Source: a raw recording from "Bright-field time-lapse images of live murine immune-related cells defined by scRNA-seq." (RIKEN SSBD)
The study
The depositors filmed single live mouse cells, then isolated each with an automated cell picker and assigned its type by single-cell RNA sequencing. One set covers three cell lines (T cell, leukemia, hematopoietic progenitor), apparently imaged as a mixture (inferred from the file name); another covers primary blood CD4+ T, CD8+ T and B cells.

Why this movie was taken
It is one of many recordings pairing a label-free movie with a sequencing-based cell type; it was not chosen for a particular event. The cell is assigned to the hematopoietic progenitor line. Greyscale bright field, one focal plane, Nikon Ti2-E inverted microscope, 20x objective; brightness is optical contrast and depends on focus, not a reporter. 30 frames, 1 min apart, 0 to 29 min. The field is a 32 x 32 µm crop, enlarged 4x to 0.08 µm per pixel, with fixed contrast. The crop appears re-centred on the cell in each frame (inferred), so travel cannot be read from position, and other objects may shift because the crop moves. Any other cell in view is of unknown type. No treatment or control is recorded; medium, temperature and substrate are unknown.

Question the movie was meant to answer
What do the shape, outline and internal texture of this cell look like over 29 min, and do they change?

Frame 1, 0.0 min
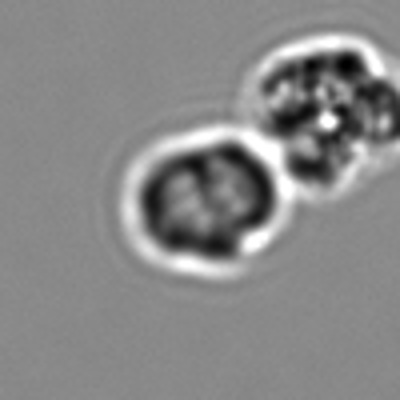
Hematopoietic progenitors are blood-forming precursors that grow in suspension, with a large nucleus in a thin shell of cytoplasm. Beneath the membrane, an actomyosin cortex holds the cell round by tension against internal pressure; where cortex is locally remodelled or detaches from the membrane, the outline can dent, ruffle or bleb within minutes. In such cells, nuclear shape, organelle movement and division also alter the internal texture. With no label or recorded treatment, the movie asks how much of this restlessness one sequenced progenitor shows over 29 min; contrast comes from refractive differences and focus.

At the start the progenitor is compact and intact, roughly 11 by 9 µm, with an almost continuous refractile edge and no long protrusion, as expected of a weakly adherent cell. Its cortex is not uniformly smooth: a notch about 0.2 µm deep indents the lower flank, roughly a quarter turn from the contact with the neighbour. Inside, two paler regions flank a darker band, perhaps a folded or lobed nucleus; late division is an alternative, but no clear cleavage furrow or separated chromosomes are resolved. The progenitor abuts a neighbour of unknown type, which is lobed and coarsely granular, possibly blebbing or degenerating. One frame cannot show whether the two adhere or merely touch.

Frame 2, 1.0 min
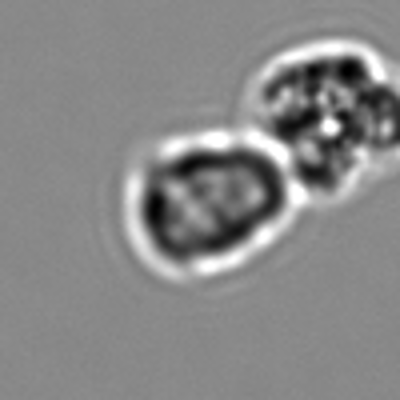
The progenitor is actively remodelling its cortex. Within a minute the notch in its lower flank has filled out into a nearly straight edge, and the body has lengthened to about 12 by 8.5 µm, a blunt wedge narrower toward the neighbour and broader at the far end. The neighbour keeps almost the same lobes and granules, so a focus change is unlikely to explain this.

Probably actomyosin tension eased at the notch and rose along the flanks, letting cytoplasm redistribute; a slight roll of the cell contributes. At the far upper shoulder the refractile edge has become faint and broken, perhaps a thin bulge or ruffle, though one frame cannot settle it.

Inside, the dark dividing band is still there but thinner and more oblique, with a pale strip on one side and a rounder pale area on the other. The interior pattern matches the previous minute best after a turn of about 12°, consistent with a folded nucleus carried round as the cell turns. A notch that vanishes this fast weakens the late-division reading, since a cleavage furrow normally deepens. The neighbour's stability also argues against vigorous blebbing there. The two cells remain in contact.

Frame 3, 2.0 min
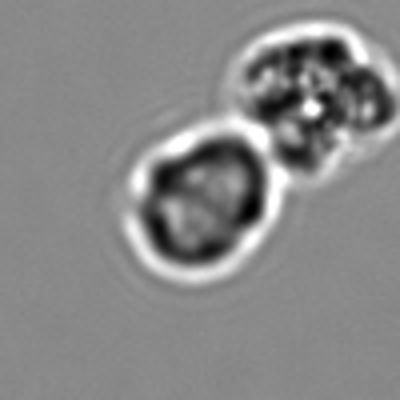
The progenitor swings about its contact with the neighbour while it goes on reshaping. Its long axis turns by about 25° and the interior pattern turns by about the same amount in the same sense, while the body centre shifts about 1.7 µm relative to that stable cell. Outline and contents moving together point to the whole cell turning, with cortical remodelling added: the far upper shoulder has drawn in and the lower side has filled outward, replacing the wedge with a rounder body. The contact persists, which allows for weak adhesion but does not prove it.

The break in the far refractile edge has also moved round in this sense. Faint grey material reaches outward through it, and the outline is not measurably indented there, so it is more likely a thin bulge, ruffle or tilted edge than an inward fold.

The darker band still separates two pale regions, now lying more obliquely from near this break toward a slight inflection on the opposite flank. A folded or bilobed nucleus turning with the cell fits this; late division stays possible, though no deepening furrow is established.

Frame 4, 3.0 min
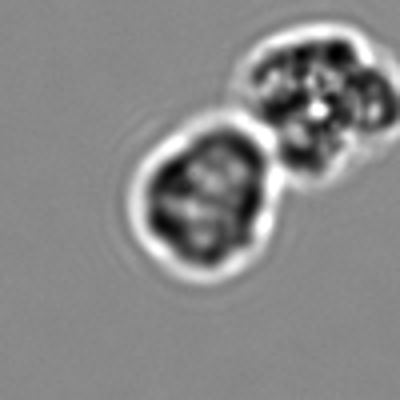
The progenitor has closed the break in its far flank within a minute: the refractile edge there is continuous again, so whatever bulged or tilted at that site was short-lived. The upper flank has filled outward a little while the lower far side has drawn in, and a small angular corner now marks the lower flank near the earlier notch. Shallow cortical features that form and relax at different sites probably reflect local shifts in actomyosin tension.

The cell also keeps turning the same way: its long axis and its interior pattern both rotate by roughly 15-18°. The dark dividing band survives, now lying almost crosswise to its starting direction, with a pale streak beside it and the broad pale regions mottled into smaller ones. A lobed nucleus carried round with the surrounding organelles fits this, though a shift in the cell's height within the focal plane could add to the mottling. The neighbour's granules are almost unchanged, so a whole-field focus change is unlikely. Because no paired indentations deepened, late division is less likely, though not excluded. Contact persists.

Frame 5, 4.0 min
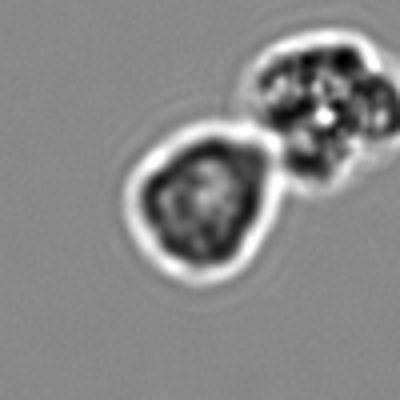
The progenitor now tapers toward its neighbour, putting out a blunt, wedge-shaped corner at the contact while the rest of the body rounds up. This corner, roughly 2-3 µm across, looks evenly grey and free of granules. It is probably organelle-poor cytoplasm, as in a bleb or a small actin-filled protrusion. Alternatively, an adhesive contact may be stretching the cell: its far edge has shifted almost 1 µm away from the neighbour while the corner stays at the junction. The straightened lower flank and slightly concave upper flank fit either reading, so adhesion is more plausible than before but unproven.

The angular corner on the lower flank has smoothed out, another short-lived cortical feature. Inside, the pale streak and split regions have given way to one broad, mottled pale area ringed by darker cytoplasm, consistent with a single large nucleus seen from a new angle as the cell rolls. That further weakens late division. The neighbour's granules keep their arrangement, so the whole field has not lost focus.

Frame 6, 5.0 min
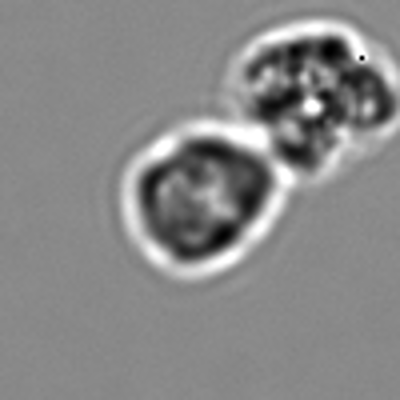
The progenitor's wedge-shaped corner has spread into a broad, rounded lobe and moved around its margin, under the neighbour's lower lobe. Relative to the stable neighbour, the tip has moved about 2-3 µm, while the cell's far edge has come back toward the neighbour by roughly 0.7 µm. The contact now lies on the lobe's upper shoulder, so the earlier idea of a corner stretched from a fixed adhesion looks weaker, though a sliding or loose attachment remains possible.

The lobe is still evenly grey and granule-poor. This fits organelle-poor cytoplasm pushed out where the cortex is weak, with the weak zone spreading sideways, or an actin-rich protrusion; rolling could also have carried it around. A shallow dent now marks the upper far flank, probably another local cortical contraction.

Inside, the mottled pale area has become branching pale streaks, with denser cytoplasm along the lower flank. This is consistent with a folded nucleus turning or deforming, and no cleavage furrow is visible.

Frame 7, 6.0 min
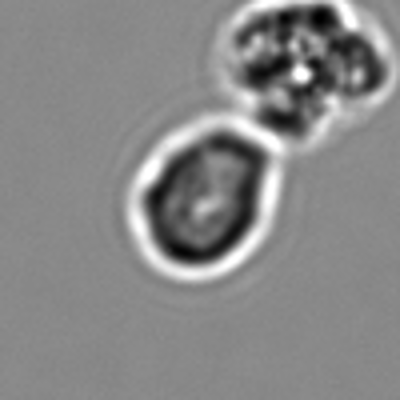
The progenitor swings around its contact with the neighbour. Measured against the neighbour's unchanged granules, its body centre has moved about 3 µm while the corner beneath the neighbour's lower lobe has shifted only about 1 µm. The gap above the contact has opened, the straight lower flank has turned, and the whole outline fits the previous minute best after a turn of about 20°. This suggests pivoting on a small, weakly adhesive patch, driven by cortical forces or by gentle fluid movement, although loose touching could still look like this.

The rounded lobe has become a blunt corner beside a flattened contact face, and it no longer stands out as a separate granule-poor region. Its cytoplasm has probably been drawn back into the body. The branching pale streaks have given way to one oval pale area with a small bright centre, ringed by darker cytoplasm. That fits a large nucleus seen at a new angle, though a height change could contribute. No cleavage furrow is visible.

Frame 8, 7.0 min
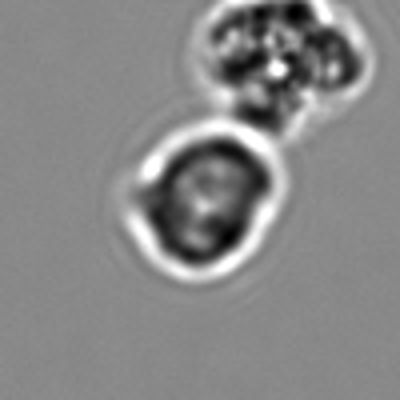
The progenitor is probably starting to push out a small, thin protrusion from its far flank, where the dent lay a minute ago. The refractile edge there is now interrupted over about 2-3 µm, and faint grey material tapers outward through the gap. A bleb or thin actin ruffle would fit, as would a local edge tilting out of focus; the neighbour's sharp, unchanged granules argue against a general focus shift.

On the opposite side, the blunt corner has rounded into a low lobe with a shallow indentation below it, so cytoplasm has probably redistributed as cortical tension changed.

Relative to the neighbour's granules, both the progenitor's body and its flattened contact face have moved about 2 µm, bringing it more squarely beneath the lower lobe. This fits sliding or rolling better than the fixed pivot suggested earlier, though weak adhesion remains possible.

The pale interior has split around its small bright centre, perhaps a folded nucleus turning; paired furrowing is not established.

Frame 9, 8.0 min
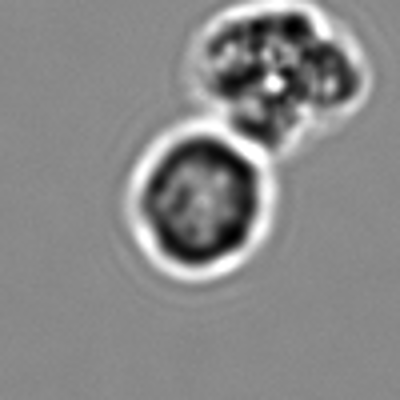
The progenitor rounds up again. The far-flank gap has closed into a continuous refractile edge, and the faint material outside it is gone. If that was a bleb, the cortex has probably reassembled beneath its membrane and pulled it back; in other cells, blebs often retract within a minute or two. A ruffle folding down or an edge tilting back into focus remains possible. The indentation on the opposite flank has also smoothed out, so neither site matured into a lasting protrusion or furrow.

Against the neighbour's unchanged granules, the progenitor's body has moved about 1 µm closer, and its contact face is straighter, even slightly hollowed, while the neighbour's lower lobe keeps its shape. The soft progenitor cortex probably yields as the cells press together. Weak adhesion, its own cortical forces or fluid drift could each supply the push.

Inside, the split has become a broad mottled pale area with several small spots, ringed by darker cytoplasm. This fits one large nucleus reorienting and further weakens late division.

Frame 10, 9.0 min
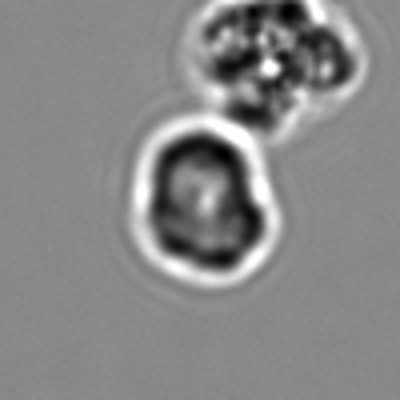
The progenitor stops rounding and becomes pear-shaped. The half next to the neighbour narrows, while the far half bulges on one side just beyond a new, shallow indentation. Actomyosin tension has probably risen around the narrower half and squeezed cytoplasm into the far end, where the cortex yields; rolling could contribute. The bulge has a continuous refractile edge and dark cytoplasm, so it looks like a broad body deformation rather than a clear, granule-poor bleb.

Against the neighbour's stable granules, the body centre has backed off by about 1.4 µm and the far end by slightly more, reversing last minute's approach. The contact narrows but appears to persist, so weak adhesion may be stretching the cell, although loose touching remains possible.

Inside, the pale area has contracted toward the narrower half around a bright elongated spot, with a dimmer zone beyond it. A nucleus deforming or turning fits. A faint opposite inflection hints at a waist, so late division cannot be excluded, but earlier indentations relaxed within minutes.

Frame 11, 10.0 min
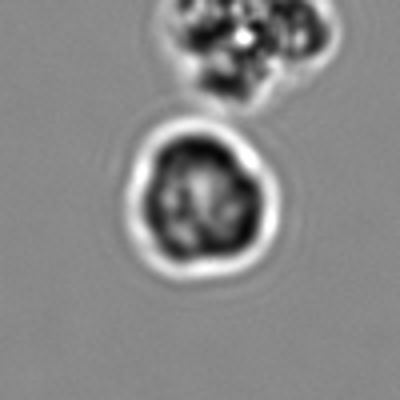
The progenitor appears to let go of its neighbour. Measured against the neighbour's unchanged granules, its body moves about 3 µm, most of it sideways around the neighbour's lower lobe and only about 1.3 µm directly away, so the parting looks more like sliding off than being pulled straight apart. A separate refractile edge now shows on both cells where one shared junction was. The neighbour's lobe keeps its shape and no tether is resolved, so any adhesion was probably weak and few-bonded, or the cells were only touching. The progenitor's own cortical forces or fluid drift could have parted them.

As it detaches, the progenitor shortens from a pear into a broader, bluntly angular body. The flank indentations now lie closer to the neighbour-facing end on both sides and are shallower. A single rotation would carry them in opposite directions, so redistributed cortical tension probably contributes. A third, shallow dent marks the far edge.

Inside, several pale patches lie between dark bands, consistent with a folded nucleus seen from a new angle. Three shallow dents around the margin fit patchy contraction better than the single waist of late division.

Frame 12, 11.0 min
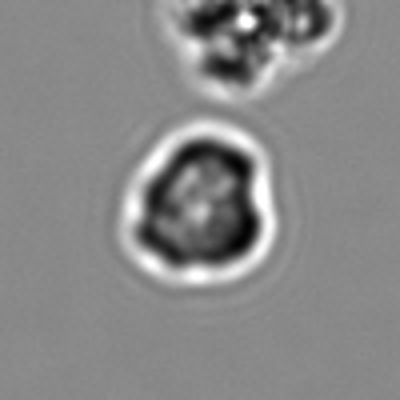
The progenitor completes its separation. Measured against the neighbour's unchanged granules, its body moves about 1.8 µm directly away, and clear background now lies between the two refractile edges where they nearly touched a minute ago. No tether is resolved and neither facing surface looks drawn out, so any adhesion was probably weak. Recentring hides which cell moved, and fluid drift could have separated them.

Freed from contact, the progenitor continues to dent itself. The hollow on the flank that first formed at 9 min has deepened again to about 0.3 µm, close to where it began, so this site seems to contract repeatedly. Smaller dents mark the opposite flank and the far edge, but they cannot be matched one to one with those of a minute ago. The interior pattern does not carry over either, so a turn within the image plane is not shown, though the cell could have rolled about another axis. Patchy cortical contraction therefore probably continues without the neighbour pressing on it.

Inside, pale patches regroup around a bright central spot, consistent with a folded nucleus deforming or turning. Several unequal dents still argue against a division furrow.

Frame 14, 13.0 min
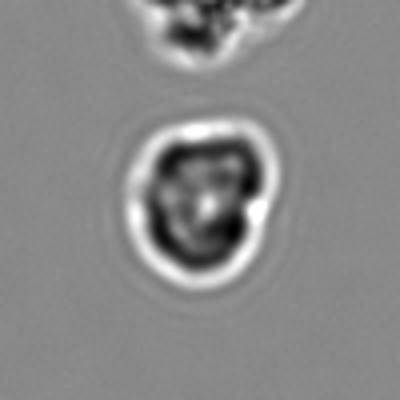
The progenitor keeps contracting unevenly without its neighbour, and one cortical dent now lasts instead of relaxing. The flank hollow deepens from about 0.3 to 0.5 µm at 12 min, then becomes a narrow cleft beside a bright refractile edge by 13 min. Sustained local actomyosin contraction probably draws it inward. Meanwhile the far edge smooths into an even curve.

Shallower dents elsewhere appear displaced by perhaps 50° in the last minute, and the cleft by less than 20°, yet the interior pattern persists and turns by only about 6°. Whole-cell rolling in the image plane therefore cannot explain the dents; contraction probably travelled around the cortex or relaxed at some sites and began at others. The progenitor shifts about 1.6 µm mostly sideways past the neighbour by 12 min, then about 2 µm more as the gap widens. In other systems, including T cells and neutrophils placed in liquid, cells can swim without adhesion, and fly fat-body cells do so through actomyosin waves that deform them (PMC12148041). Weak substrate traction or drift could equally explain this travel.

A pale streak near the cleft shortens to a compact central spot, consistent with a folded nucleus deforming. Because this dent deepens, division deserves renewed caution, but no symmetric furrow or separated chromosomes are resolved.

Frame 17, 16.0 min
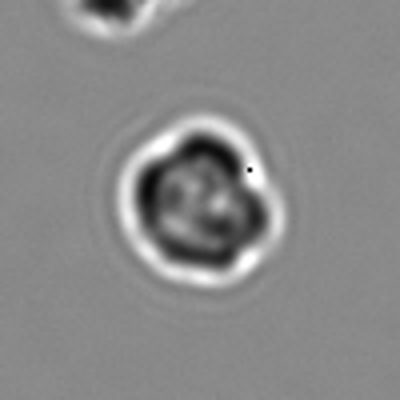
The progenitor relaxes its cleft, then contracts again at much the same place. By 14 min the flank is almost flat in a rounder, slightly angular body; a hollow about 0.2 µm deep returns at 15 min and reaches about 0.4 µm by 16 min, with two shallower hollows giving a three-lobed shape. Tension at this site probably eases and rebuilds, as if one patch of cortex, or a fold beneath it, were predisposed to contract. That fits patchy actomyosin contraction better than a furrow, further weakening late division.

The interior pattern is replaced as the cleft relaxes, then persists from 14 to 16 min, turning by about 12-18° each minute. The hollow shifts in the same sense by a similar amount in the last minute, so modest rolling probably combines with cortical contraction around a folded nucleus. The tiny black point in the brightest edge is probably pixel saturation, not a granule.

Against the neighbour, the progenitor first moves about 2 µm, partly sideways and partly back toward it, backs off by about 1 µm, then separates by 5-6 µm in the final minute. Such a burst without a clear front and rear suits drift or rolling, though active migration remains possible.

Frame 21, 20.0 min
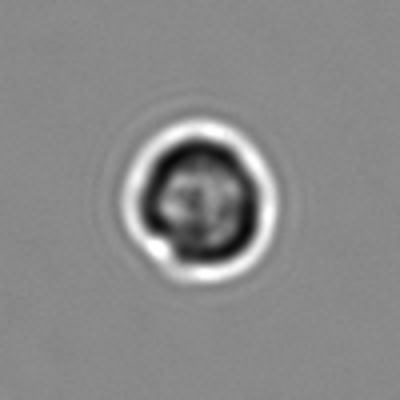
The progenitor trades its three-lobed form for a nearly round one, as cortical contraction narrows to one site at a time. By 17 min it has lengthened to about 11 by 9 µm, two hollows have filled out and the recurrent flank cleft remains deep. That cleft broadens and shallows by 18 min but is still present at 19 min, as the cell shortens, so tension is probably evening out around the cortex. The last minute is quick: the flank fills in while a sharp notch appears near the opposite lower margin. A small dent seen nearby at 19 min probably shifted and deepened. A large roll carrying the old cleft around would look similar, and the interior pattern, largely kept from 17 to 19 min, is also replaced in this minute.

The neighbour recedes about 3.5 µm more by 17 min and is then out of view, so this reshaping needs no continuing contact. The one-sided cleft relaxes without a matching furrow, further weakening division. Inside, the scattered pale patches gather into a mottled centre within an evenly dark rim, consistent with a large nucleus in a rounder cell, although a height change could contribute.

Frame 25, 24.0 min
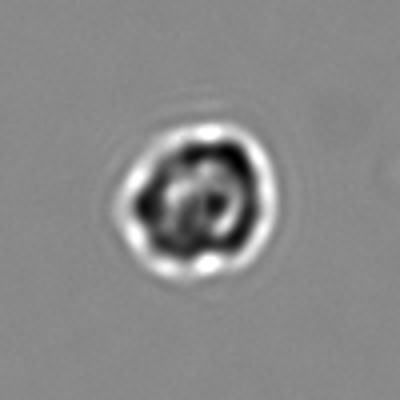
The progenitor's cortex runs through another cycle of relaxation and renewed patchy contraction. At 21 min the notch widens into a shallow hollow, leaving a blunt corner beside it; by 22 min both are gone and the cell is a smooth oval whose projected area has fallen by about 12% in one minute. A cell drawing itself up into a taller, more spherical form would look like this, although a change of focus could contribute. It stays smooth at 23 min, although its long axis has swung by more than 50°, through rolling or redistributed tension. The last minute is abrupt: a sharp lower notch, a flank corner and several flattened stretches appear together, as the area recovers and the cell moves about 5 µm relative to faint background objects. Several actomyosin patches have probably tightened almost at once, so the single-site contraction at 20 min was only a brief phase.

Inside, the mottled centre gives way to a compact dark spot, about 1 µm across, beside a bright arc. A nuclear fold, nucleolus or vesicle could look like this, and a height change may sharpen it, since no focused neighbour remains for comparison. The notch has no clear matching furrow, so division remains unlikely.

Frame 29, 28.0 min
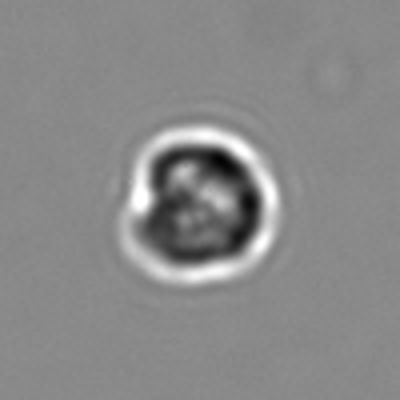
The progenitor moves from many-sided contraction to one dominant cleft. At 25 min its cortex is pulled into a polygon, probably by several tightened actomyosin patches. A minute later the polygon's corners and bright flats fit best after a turn of about 45°, so the outline probably rolled round as a whole, or its contractions travelled together. By 27 min the body is rounder, but two notches face each other with a third flattened site between. A minute later the upper notch has filled, while the lower one has either shifted 40-50° around the margin and deepened or been replaced by a new cleft. The loss of its partner argues against a division furrow.

Cytoplasm has probably been squeezed into the lobe below the cleft, which is evenly grey and granule-poor, with a faint rim; a bleb-like bulge or a tilted edge could explain it.

A dark spot with bright arcs lies on the opposite side of the interior at 25 min, but the rest of the pattern does not carry over, so it may be a different structure. From then on the texture is largely replaced each minute. Two faint out-of-focus background features shift together, suggesting displacements of about 4-5 µm in the first and third minutes but only about 1 µm as the cleft deepens, so reshaping does not need travel.

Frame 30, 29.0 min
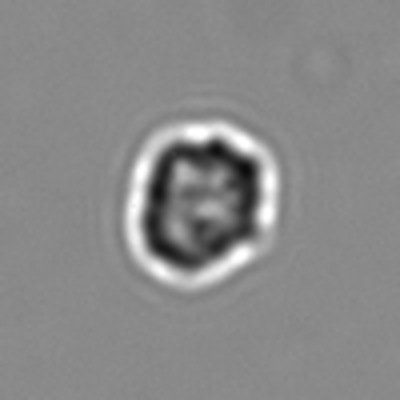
The progenitor ends the movie still cycling between contraction and relaxation. Its dominant cleft opens completely within a minute and the granule-poor lobe below it merges into a smooth flank, so cortical tension there has probably eased and cytoplasm has flowed back. Contraction now appears in several small sites elsewhere: a shallow upper notch and flattened sides make the longer body polygonal. A roll out of the focal plane could also hide the cleft.

On the opposite lower flank, a faint-rimmed grey corner about 1 µm wide projects between two bright edges, perhaps a small bleb, a ruffle or a tilted edge. A dark spot beside a pale arc resembles the pattern at 24 min, but cannot be identified as the same structure. The background feature shifts only about 1.3 µm, so this large reshaping again needs little travel.

Over 29 min the cell stays intact, and its clefts keep reversing without cleavage, consistent with a restless cortex around a deformable nucleus rather than division.

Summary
The progenitor is a weakly attached, roughly 10 µm cell whose outline probably reflects a balance between actomyosin tension in its cortex and internal pressure. Local tightening would fold the surface and push cytoplasm elsewhere, and relaxation would let it flow back. From 0 to 3 min the cell turned by about 40-50° beside its neighbour, carrying a dark internal band round with it. It changed from notched to wedge-shaped (1 and 4 min), rounder (8 min) and pear-shaped (9 min), then slid off its neighbour at 10-11 min with no visible tether, so any adhesion was probably weak. Reshaping continued without contact. One flank hollow recurred from 9 to 19 min, deepest as a cleft at 12-13 and 16-17 min and nearly flat at 14 min. A nearly round body with one notch at 20 min became a smooth oval at 22-23 min. Many-sided contraction returned at 24-26 min, a deep cleft formed at 28 min, and it opened by 29 min. Relative to its neighbour the progenitor also travelled, by 1-6 µm a minute after parting and mostly in one direction; drift and active movement cannot be told apart. Rolling contributed in some minutes, clearly at 0-3 and 14-16 min. The cell neither divided nor broke up.

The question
The movie clearly shows that outline and shape change: the progenitor stays compact, with a mostly continuous refractile edge. Most notches, corners and lobes come and go within a minute or two, but the flank hollow keeps returning for about 10 min. Compare 0, 4, 9, 16 and 29 min. The neighbour's constant granules, visible in part to 15 min, show that a general focus change cannot explain the early reshaping. The texture question is answered only partly. A mottled pale interior within a darker rim persists. Until about 19 min its streaks often carry over from one minute to the next, with small turns; afterwards the pattern is largely replaced each minute. One unlabelled focal plane cannot separate nuclear deformation from rolling or height change. Restlessness does not define this line: another progenitor recording shows even larger lobes, one stays round for 29 min while its texture still changes, and a T-line cell reshapes too. The cause of the reshaping is untested.

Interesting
1. The cortex alternates between smooth phases (8 and 22-23 min), when the projected area is smallest, and abrupt multi-site contraction (24 min). This could be excitable Rho-actomyosin activity, which produces contraction pulses in the cortex of other cells (PMC9000090). At 12-13 min dents seemed to shift around an interior that barely turned, which would suit travelling contraction. I am confident that the shape reverses, but only moderately confident in the mechanism. Imaging every few seconds with a myosin reporter, with and without a ROCK inhibitor, would test it.

2. The progenitor forms granule-poor corners or lobes (4-5, 28 and 29 min) and brief breaks in its refractile edge (1-2 and 7 min), most of which disappear within a minute or two. They could be blebs, ruffles or tilted edges; confidence is low. Membrane and F-actin labels in three dimensions would distinguish them: a new bleb should first lack cortical actin, whereas a ruffle should be actin-rich.

3. The neighbour keeps almost the same granule pattern for as long as it stays in view, while the progenitor reshapes beside it. It may be dead or degenerating, or simply a less active cell type. I am confident in the contrast but not in its cause. Annexin V, a membrane-impermeant DNA dye and sequencing of that cell would test it.

